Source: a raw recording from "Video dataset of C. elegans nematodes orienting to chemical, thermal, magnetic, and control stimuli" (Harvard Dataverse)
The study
The authors film groups of wild-type (N2) day-1 adult C. elegans in chemical, thermal or magnetic gradients and in controls, track centroids, and compare behavioural strategies.

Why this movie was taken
It is one of several repeats of the linear chemical gradient assay. Nominally 20-30 worms are placed together in a droplet at the centre of a 10 cm square of agar; they can crawl away only once it is absorbed, at an unrecorded time. The attractant diacetyl (0.1%) was painted along one plate edge, out of view, 25 min before the assay; its direction in the image is unknown. Single greyscale USB-microscope view, no fluorescent marker: worms are small bright curves. About the central 36 mm is seen, roughly 56 µm/pixel (inferred). 360 frames, 5 s apart, 0 to 29 min 55 s (inferred; no timestamps). Body undulations are not resolved; worms merge when clumped and may leave or re-enter the view. Background subtraction dims worms that stay put for nearly the whole movie and leaves dark halos around clumps. Grid lines and the dark cross are taken to be plate features, reflections or pen marks of unknown meaning.

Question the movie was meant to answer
How do the worms' positions change over time in a diacetyl gradient, and is there any shared direction of movement?

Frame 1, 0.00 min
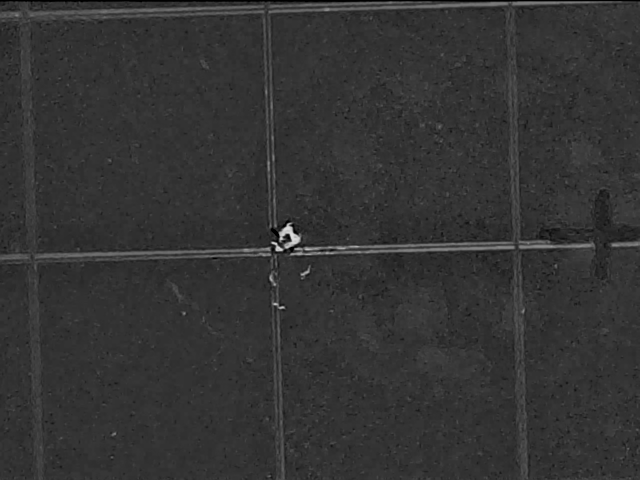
Each adult *C. elegans* here is a small navigator, about 1 mm long, with 302 neurons. In other work, dilute diacetyl binds the receptor ODR-10 on the AWA olfactory neurons, which signal through G proteins and OSM-9/OCR-2 TRPV channels. Downstream interneurons then bias the motor circuit: falling odour triggers more reversals and sharp turns, while differences sensed across head swings gradually steer the forward path. A worm thus reads a gradient largely by comparing concentrations over time as it crawls. The assay asks whether many worms, released together with the odour source out of view, develop a shared heading or simply scatter.

At the start, most of the group is still concentrated at the release point, in a compact mass of merged bodies only a couple of millimetres across. Surface tension in the remaining droplet probably holds them there, since swimming worms cannot gain traction on the agar until the liquid is absorbed; the ring-like outline could reflect worms gathered at its edge, though background subtraction could also darken the centre. About three worms lie separately within a few millimetres, all on the same side of the clump. They may have escaped early or been deposited outside the drop. One frame cannot show their direction of travel, so it gives no evidence yet of attraction.

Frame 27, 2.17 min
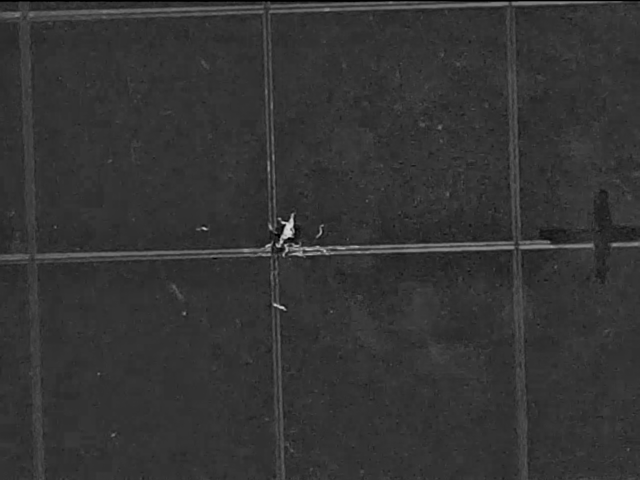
The group is starting to break out of the release point, a few worms at a time, though the first clear moves go the other way. Two of the early outliers crawl back into the mass within about 40 s, so dry enough agar and working traction do not by themselves carry worms away. The ring has closed into a ragged, elongated mass with bodies projecting from its edge. Because the central gap filled within about a minute, it was probably a real space between worms rather than a fixed subtraction artefact. The droplet is probably being absorbed unevenly, so worms at its thinning margin gain traction first, though tangling could also delay their exit.

One worm leaves and holds a nearly straight course, ending about 4-5 mm away at very roughly 30 µm/s. That is slower than typical crawling on agar in other work, perhaps because the surface is still wet. Another leaves on the opposite side but advances only slightly, while several spread just beside the clump. A third early outlier drifts back toward the group more slowly; the farthest straightens but stays put, so it may be inactive.

These opposing exits show release, not yet a shared heading up the diacetyl gradient.

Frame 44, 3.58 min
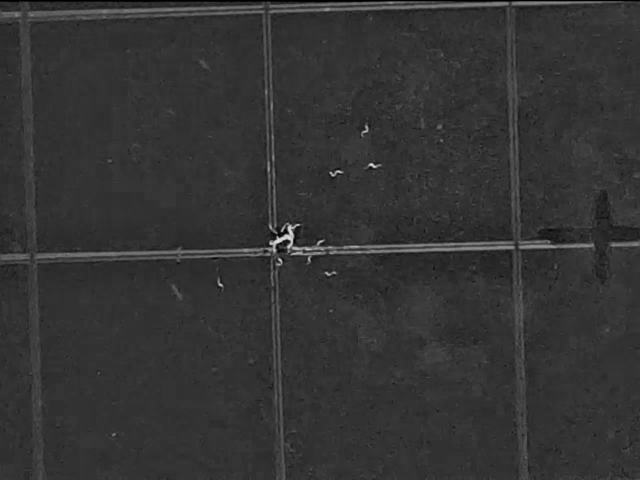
Release is accelerating: the clump loosens from a dense mass into a thin, branching tangle as worms gain traction and peel away. Several free worms now cover roughly 100-150 µm/s between successive positions, much faster than the earlier leaver and close to normal crawling in other work, probably because the agar there has dried. That early leaver remains slow and curves on the opposite side.

Two or more worms leave in single file, and three end within the same sector, about 5-8 mm from the release point. Their bodies then point different ways. A shared exit or body contact could explain the file as readily as diacetyl. At least one other worm probably reverses or turns sharply, since worms in that sector give way to others on the adjacent side.

The outlier I called possibly inactive begins crawling after 2.8 min, so it was only paused. The early bias is suggestive, but does not yet demonstrate chemotaxis.

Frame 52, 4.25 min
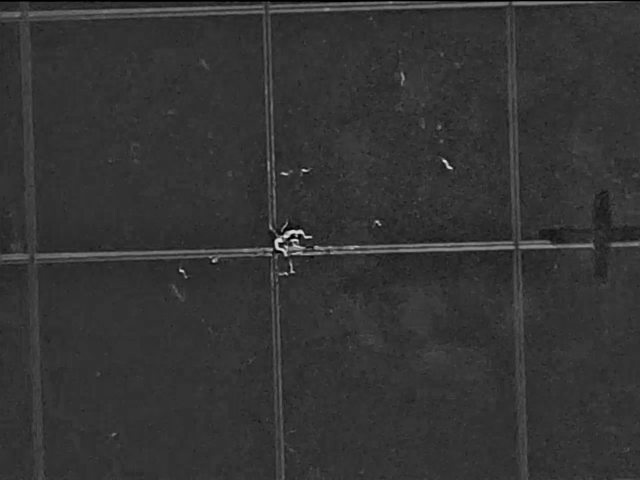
The freed worms are now choosing independent headings instead of sharing one. The three that gathered in one sector split: one crawls steadily outward at about 100 µm/s and a second travels sideways, then stops or backs up slightly. The third moves about 1 mm back toward the release point, then redirects and leaves at roughly 180 µm/s. That sequence fits a reversal followed by a reorienting turn, though head and tail cannot be told apart. Falling diacetyl could trigger such a turn, but in other work worms also make them spontaneously in local search away from food.

Near the clump, one worm exits and ends beside the sideways traveller, another arcs outward, and at least one returns to touch a neighbour. On the opposite side, two worms advance and turn slowly. Most of the group remains entangled in looser, curved strands, so my earlier "accelerating" release was premature. The early bias has weakened, without revealing an up-gradient direction.

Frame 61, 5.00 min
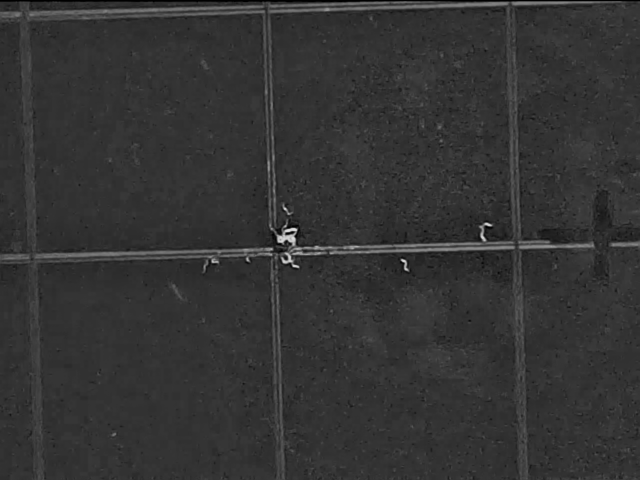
Several freed worms are now roaming in fast, fairly straight runs, with a partial shared direction. The farthest-outward worm crawls at about 200 µm/s toward the edge of view and then disappears, probably having left. Two worms meet, touch and separate, so their identities are uncertain. One then runs about 8 mm at nearly 200 µm/s past the release point's flank, while the other drifts back beside the clump. Two more, released earlier on different tracks, converge at about 100-140 µm/s and touch roughly 11 mm out.

Three worms thus advance toward one side, as odour-guided steering could produce, but some paths cross that axis and three is too few to separate diacetyl attraction from chance. On the opposite side, a worm leaves at only about 45 µm/s, one barely moves and another crawls back toward it. Local wetness or individual state could explain their slowness.

The remaining worms, which had been spreading, draw back into two tight knots, so release is intermittent.

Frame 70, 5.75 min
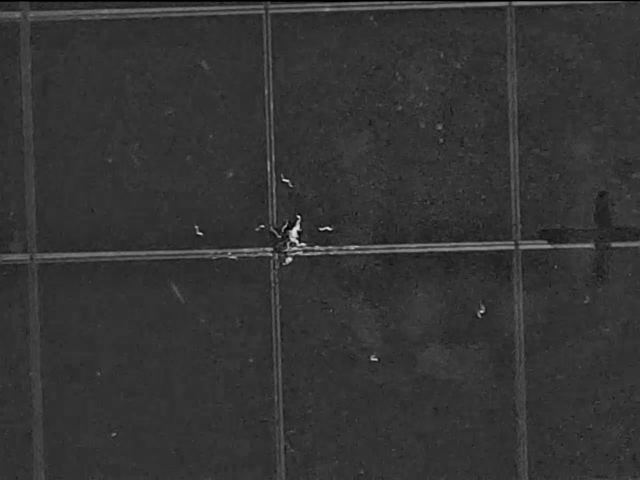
The three outward-bound worms give up the shared heading noted earlier, all swinging toward the same flank. The pair that touched separates: one resumes outward, then curves to that flank at about 180 µm/s, while the other turns across at about 90 µm/s. The third runs at roughly 200 µm/s, then bends through more than a right angle and starts back, slowing at the end. Its smooth arc looks more like gradual steering than a reversal. Detecting weaker diacetyl ahead could produce this, but so could spontaneous curving; three worms turning alike is still weak evidence for a gradient.

At the release point, the two knots open into a ring and then strands before gathering into an elongated mass. Two worms beside it touch and part, one leaving at nearly 200 µm/s at right angles to the other. On the opposite side, two worms also meet and separate, one moving off at 50-70 µm/s, while another drifts back toward the group. Overall dispersal continues without a common direction.

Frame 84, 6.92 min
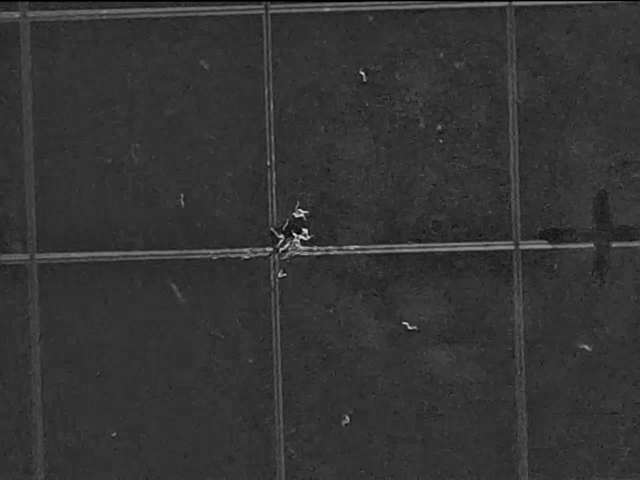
The freed worms are now turning more than travelling, mixing runs with sharp reorientations, as in exploratory search. Of the three that swung toward one flank, one curves smoothly and heads back toward the release point at about 90 µm/s. Another doubles back, runs flankward at roughly 160 µm/s, then retraces about 1 mm, probably a reversal. The farthest-out worm cuts sharply back, then resumes outward. Their shared turn thus dissolves into separate paths.

On the opposite side, a slow worm retreats about 0.7 mm, pauses and leaves at nearly a right angle. In other work such reversal-and-turn bouts become likelier when attractant falls, but they also occur spontaneously.

One worm leaves the clump's neighbourhood almost straight at about 170 µm/s, away from the flank that drew the trio, while another nearby drifts back into the group. The clump opens into a loose ring, then two small clusters with separate bodies visible. Dispersal proceeds, but no diacetyl direction emerges.

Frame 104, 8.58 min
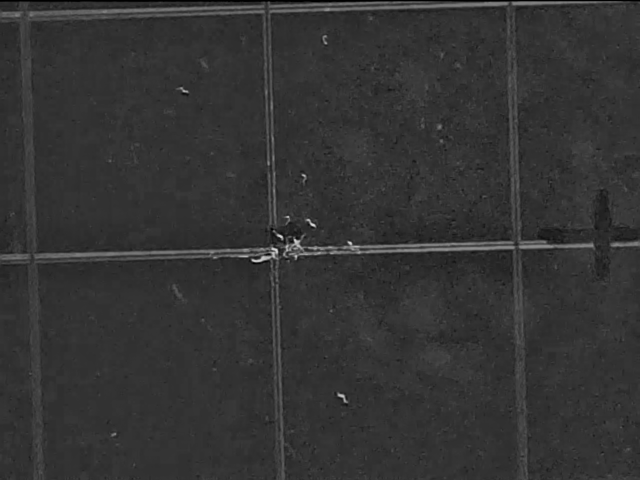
The roaming worms are in search mode, with runs broken by backtracking, but their net displacements now share a weak lean away from the flank that drew the trio. One worm lingers for about half a minute, then runs that way at about 140-150 µm/s. Another doubles back, pauses, then resumes the same heading. The worm returning toward the release point reaches about 100 µm/s, backs up slightly, then advances to within about 4 mm of it. The most flankward worm crawls at least 10 mm of zigzags yet gains only about 1 mm. The farthest-out worm also turns somewhat that way before disappearing, probably out of view.

If diacetyl rises in that direction, this fits suppressed turning during up-gradient runs, but with so few worms spontaneous search fits equally well.

At the release point, clusters merge and split again into individually visible bodies. One worm drifts off at only about 20 µm/s, while another appears to go out and partly return. Separation alone therefore does not ensure departure; contact or residual moisture may retain them.

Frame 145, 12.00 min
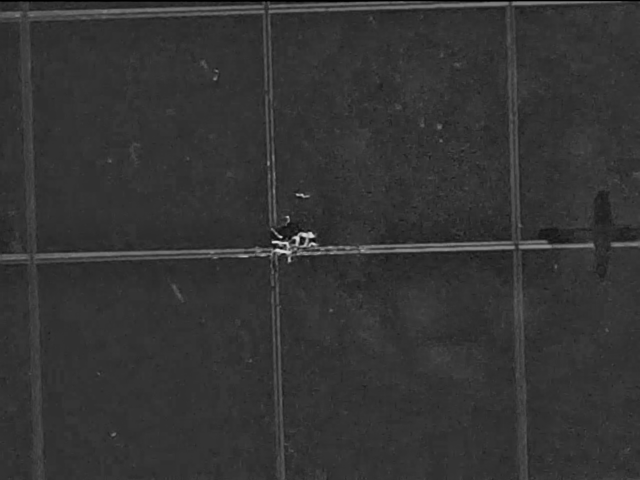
Dispersal has stalled, and now even a far traveller comes home. The worm that had been crawling back from about 11 mm away pauses some 4 mm out, probably lying along the groove for about 45 s, then covers the remaining distance at roughly 100 µm/s and rejoins the group by about 10.7 min. A worm that can crawl that far and return is not trapped by liquid, so a reorienting turn, contact or some cue left at the release point is likelier; diacetyl painted at the plate edge would not obviously draw it there. The worms still at the release point keep moving but do not get away, rejoining into linked strands that shift, contract and spread. Two bodies beside the clump keep the same shape throughout, so they are either inactive worms or residual subtraction images.

The free worms search without net progress. One crawls a loop of more than 10 mm at roughly 90-115 µm/s, yet ends about 2 mm from its start. Another, about 3.5 mm from the release point, lingers for over two minutes and then drifts some 1 mm inward. A third runs outward, backtracks about 4 mm, then backtracks about 2 mm again before a final run at about 150 µm/s takes it out of view, while a worm on the opposite side had vanished earlier, probably by exiting too. These opposite departures and the loop weaken the shared lean I suggested, and diacetyl guidance remains undemonstrated.

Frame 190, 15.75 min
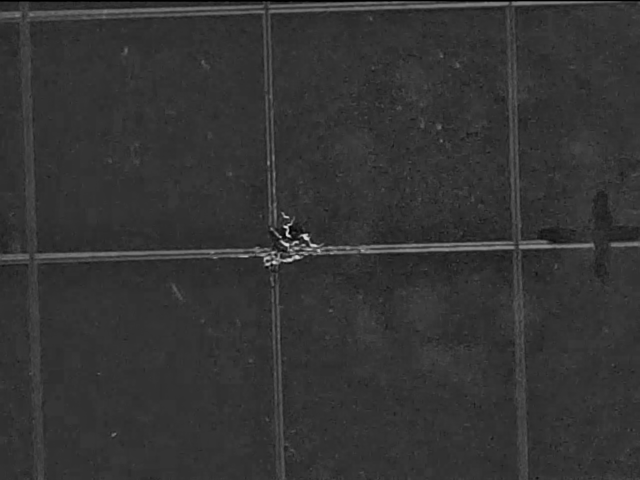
The worms near the release point are cycling between short excursions and contact, so the stall continues. The strands spread across to the opposite side of the release point, open widest around 14.5 min, then contract into an elongated row on that side, leaving a smaller group behind. The worm lingering about 3.5 mm away behaves the same way on a larger scale: it drifts in to about 2 mm, dwells there for well over a minute, swings back out to about 2.6 mm, then crawls in and rejoins the others by the end. Since individual worms crawl freely here, trapping by liquid alone now looks less likely; repeated contact, reversals or local search could hold them.

Farther out, one worm, probably re-entering view, crawls in at about 120 µm/s, dawdles, turns sharply and runs back out over the same border at about 150 µm/s. On the opposite side a single worm stays in view throughout, looping for about 25 mm at an average near 115 µm/s yet ending only about 5 mm from where it began; it is faint but still roaming at the end. Neither path reveals a diacetyl direction: both show vigorous crawling without a kept heading.

One of the two bodies I called unchanging has shifted slightly and changed shape, around 12.2 min, so it is a real, mostly still worm.

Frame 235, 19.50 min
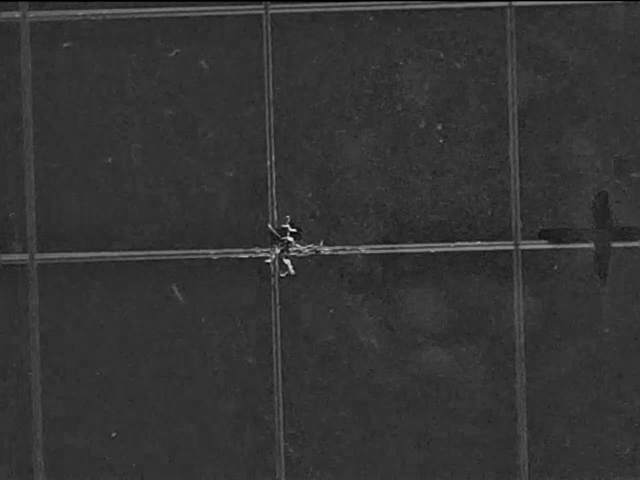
Dispersal resumes, but only by a few individuals. Around 16.3 min two worms stand up to about 4 mm from the group and then part in behaviour: one turns back and rejoins within about 20 s, while the other commits to a nearly straight run of about 17 mm at roughly 210 µm/s, passing the dark cross and leaving view. So long a run without a reversal is what suppressed turning looks like; an up-gradient heading and a spontaneous dispersal run would both produce it.

Another worm breaks away soon after. It covers roughly 19 mm at about 135 µm/s and swings smoothly from its outward course to a heading well over a right angle away. Such a sustained arc suggests gradual steering more than abrupt reversals, but diacetyl guidance and a spontaneous turning bias would look alike here. A third, near another border, shifts only about 1 mm in two minutes, as in dwelling or local search; it is probably the worm that looped earlier, so one animal can pass from roaming to dwelling. The three share no heading.

The worms left behind separate, then regroup, two or more packing into a thick strand. Freely crawling bodies that keep rejoining favour contact or local search over trapping, without proving attraction between worms. The nearly still worm beside the group changes posture once more, near 17 min.

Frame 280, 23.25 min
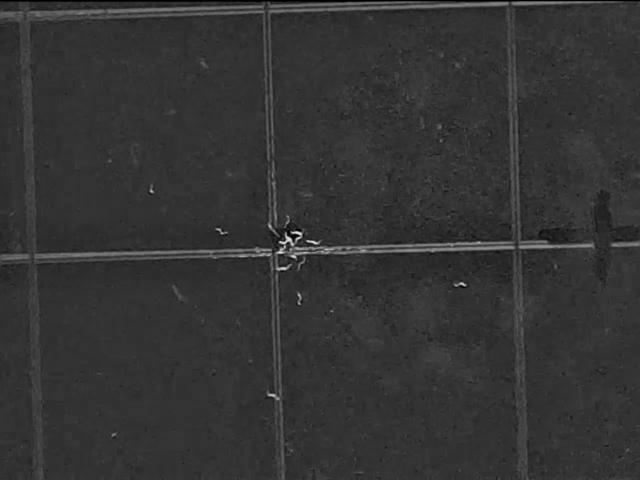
The long stall gives way to a broader breakout: by the end four newly departed worms stand about 3-10 mm from the group on several sides, and an earlier leaver roams beyond them. First come failed or hesitant exits: around 20.8 min several worms cross to one side of the release point, and most rejoin or linger. From about 21.7 min committed runs follow. Two worms touch just outside the group and part: one arcs away over more than 10 mm at about 160 µm/s, while the other goes a few millimetres out, turns back and, if its identity holds as it crosses the groove, reaches the opposite flank. Another slips out and runs outward at nearly 175 µm/s, and a fourth leaves on the far side at only about 80 µm/s.

The earlier long-distance leaver never settles. It curves on for about 28 mm at an average near 127 µm/s, sweeps back to within about 4.5 mm of the group, then turns away without rejoining, so passing near other worms does not by itself recapture a roamer.

In other work, worms taken off food switch after roughly 15 minutes from local search, rich in reorientations, to long dispersal runs [PMC4358340], although only about half of individuals show one clear switch [PMC12310198]. That could contribute here, as could agar drying or loosening contacts. Such divergent headings favour renewed dispersal over common diacetyl guidance, though later turns could still bias their paths.

Bodies remaining at the centre stay close but change partners and posture, so most are active.

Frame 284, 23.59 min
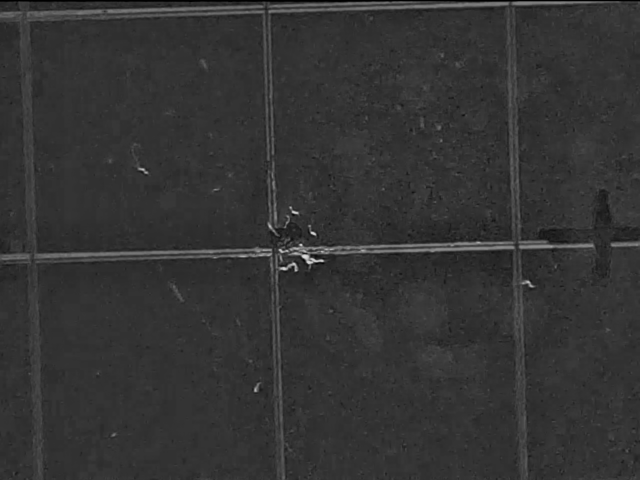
The breakout splits into committed runs and a failed exit. The worm approaching the dark cross keeps crawling almost straight for about 3.7 mm at roughly 185 µm/s, as expected when the motor circuit holds forward locomotion and suppresses turns. On the opposite side, one worm gains about 1.3 mm outward; a neighbour travels sideways at about 140 µm/s, then turns and starts to arc round the group instead of leaving it. The farthest worm from the group on a third side curves, then nearly stops. Such different headings again give no sign of a shared diacetyl response.

One worm that had separated by about 3 mm comes back and rejoins the others within 15 s, so my "broader breakout" was partly temporary. It curls on the way, probably a reorienting turn. Meanwhile the central knot empties: two worms step out along one side while several pack together on the other. Local search or contact could explain this regrouping.

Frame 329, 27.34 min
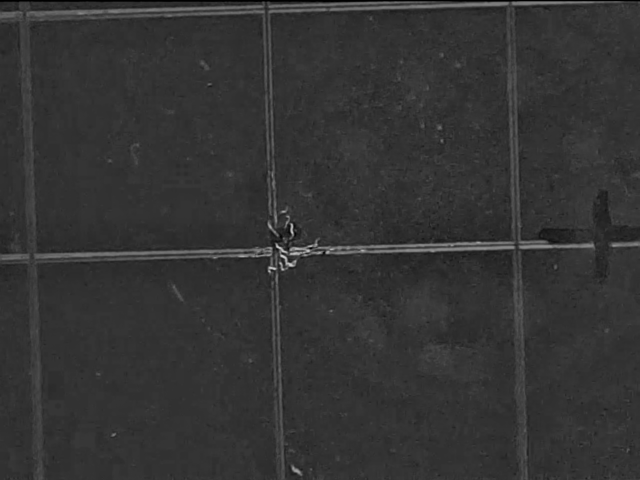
The assay is draining its runners while a core of worms stays in local search. The worm passing the dark cross holds its run at about 175-185 µm/s and probably leaves view. Two worms step out of the group together and then separate: one appears to turn back and rejoin, while the other runs outward for about 11 mm at 130-170 µm/s to a neighbouring border and disappears. The worm that had slowed on that side wanders, then crosses the same border first. A little later a worm enters over that border, crosses in an arc at roughly 150-185 µm/s and bends back to it. The shared exit side is therefore weaker evidence than it looks, because traffic there runs both ways; it leaves diacetyl steering unproven.

Elsewhere, a single worm zigzags about 30 mm at an average near 135 µm/s for a net gain near 7 mm, so it is roaming with frequent turns.

The central worms branch outward, then regroup within about 3 mm. Their repeated repositioning shows they can crawl, favouring contact or reorientation over immobility. The two bodies beside them keep the same posture here; the one that shifted earlier must be a nearly still worm, the other could still be a residual image.

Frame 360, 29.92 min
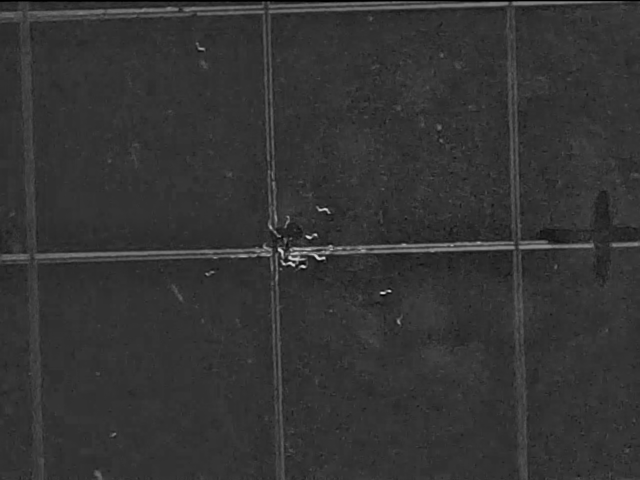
The movie ends with local search at the release point spilling into another incomplete breakout. Around 28.2-28.7 min two worms crawl out on the side of the dark cross, reaching about 5-7 mm from the group. They then diverge. The farther one swings round and crawls straight back at up to about 190 µm/s, reaching the group by about 29.4 min. The other runs on at roughly 140 µm/s, then turns sharply near the end and heads back too.

By the last frame two bodies stand out on this side again: the runner doubling back, and a fresh leaver advancing at about 150 µm/s. Two more stand up to about 3 mm out, and one leaves on the opposite flank. Two others roam near far borders, away from the cross. The central worms spread and regroup, many now individually visible, so reorientation and contact explain their retention better than trapping does.

Most separated bodies near the group finally lie toward the cross. Because both earlier leavers on that side turned round within 5-11 mm, and the odour direction is unknown, this is only a weak lean: the movie shows prolonged, intermittent dispersal, not demonstrated diacetyl chemotaxis. Worms that left view may have oriented unseen.

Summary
*C. elegans* navigates by adjusting runs, reversals and turns. In other work, diacetyl sensed through ODR-10 on AWA neurons biases these movements up-gradient. Here most worms begin in a ring-like clump (0 min), probably held by the droplet. A few escape by 2.2 min, though early outliers also crawl back in, and by 3.6 min some crawl at 100-150 µm/s, probably because the agar beneath them has dried. At 5 min three run toward one side at up to about 200 µm/s, but by 5.75-7 min they turn to one flank and then separate; one of the far runners is back in the group by about 10.7 min. Free worms then search with loops and backtracking, and dispersal stalls around 9-16 min as leavers rejoin. Scattered exits resume near 16-19 min, including one straight 17 mm run past the dark cross at about 210 µm/s. A broader breakout follows at 22-23 min, with runs of about 80-175 µm/s on several sides. Some worms return. At 29.92 min active worms still linger at the centre. Drying, repeated contact and a shift from local search to dispersal probably all contribute.

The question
The movie answers partly. It clearly shows how positions change: the compact group at 0 min loosens, sheds worms intermittently, and remains near the release point at 29.92 min. It shows no sustained shared direction. The side-ward lean at 5 min has dissolved by 8.58 min, when free worms lie on several sides; separated worms again stand on different sides at 23.25 min, and worms leave view over at least three different borders. At 29.92 min most separated bodies near the group lie toward the dark cross, but two worms that went that way after 28 min had already turned round. A no-stimulus control recording also keeps a clump at the release point for most of the half hour and sheds worms in several directions, so lingering and scatter need no odour. Few free worms, uncertain identities, unseen exits and the unknown odour direction prevent a test of diacetyl attraction, so these frames neither demonstrate nor exclude chemotaxis.

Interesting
1. Mobile worms keep rejoining the group (about 9-16, 23.5 and 29.4 min), one from about 11 mm away. Contact, local search, residual moisture or a cue left at the release point could retain them; rejoining is fairly certain, its cause is not. Pheromones usually repel adult hermaphrodites in other work [PMC5543152], so simple pheromone attraction is not the obvious answer. Compare single and grouped worms on dry agar, then pheromone-deficient *daf-22* or touch-defective *mec-4* mutants.

2. Renewed exits around 22-23 min could mark the switch from local to global search known after food removal [PMC4358340]. Confidence is low, since only about half of worms show one clear switch [PMC12310198], and drying and contact also change. Vary time off food before release, and score reversals in tracked individuals.

3. Two bodies beside the group hold nearly constant positions from about 6 and 8 min while neighbours crawl. Both places look dark at 0 min, as if later occupied. One body changed posture near 12.2 and 17 min, so it is almost certainly a quiescent or injured worm; the other, which only lengthened slightly, could be a worm or a subtraction residue. Check raw video, then film at higher magnification and test the response to touch.

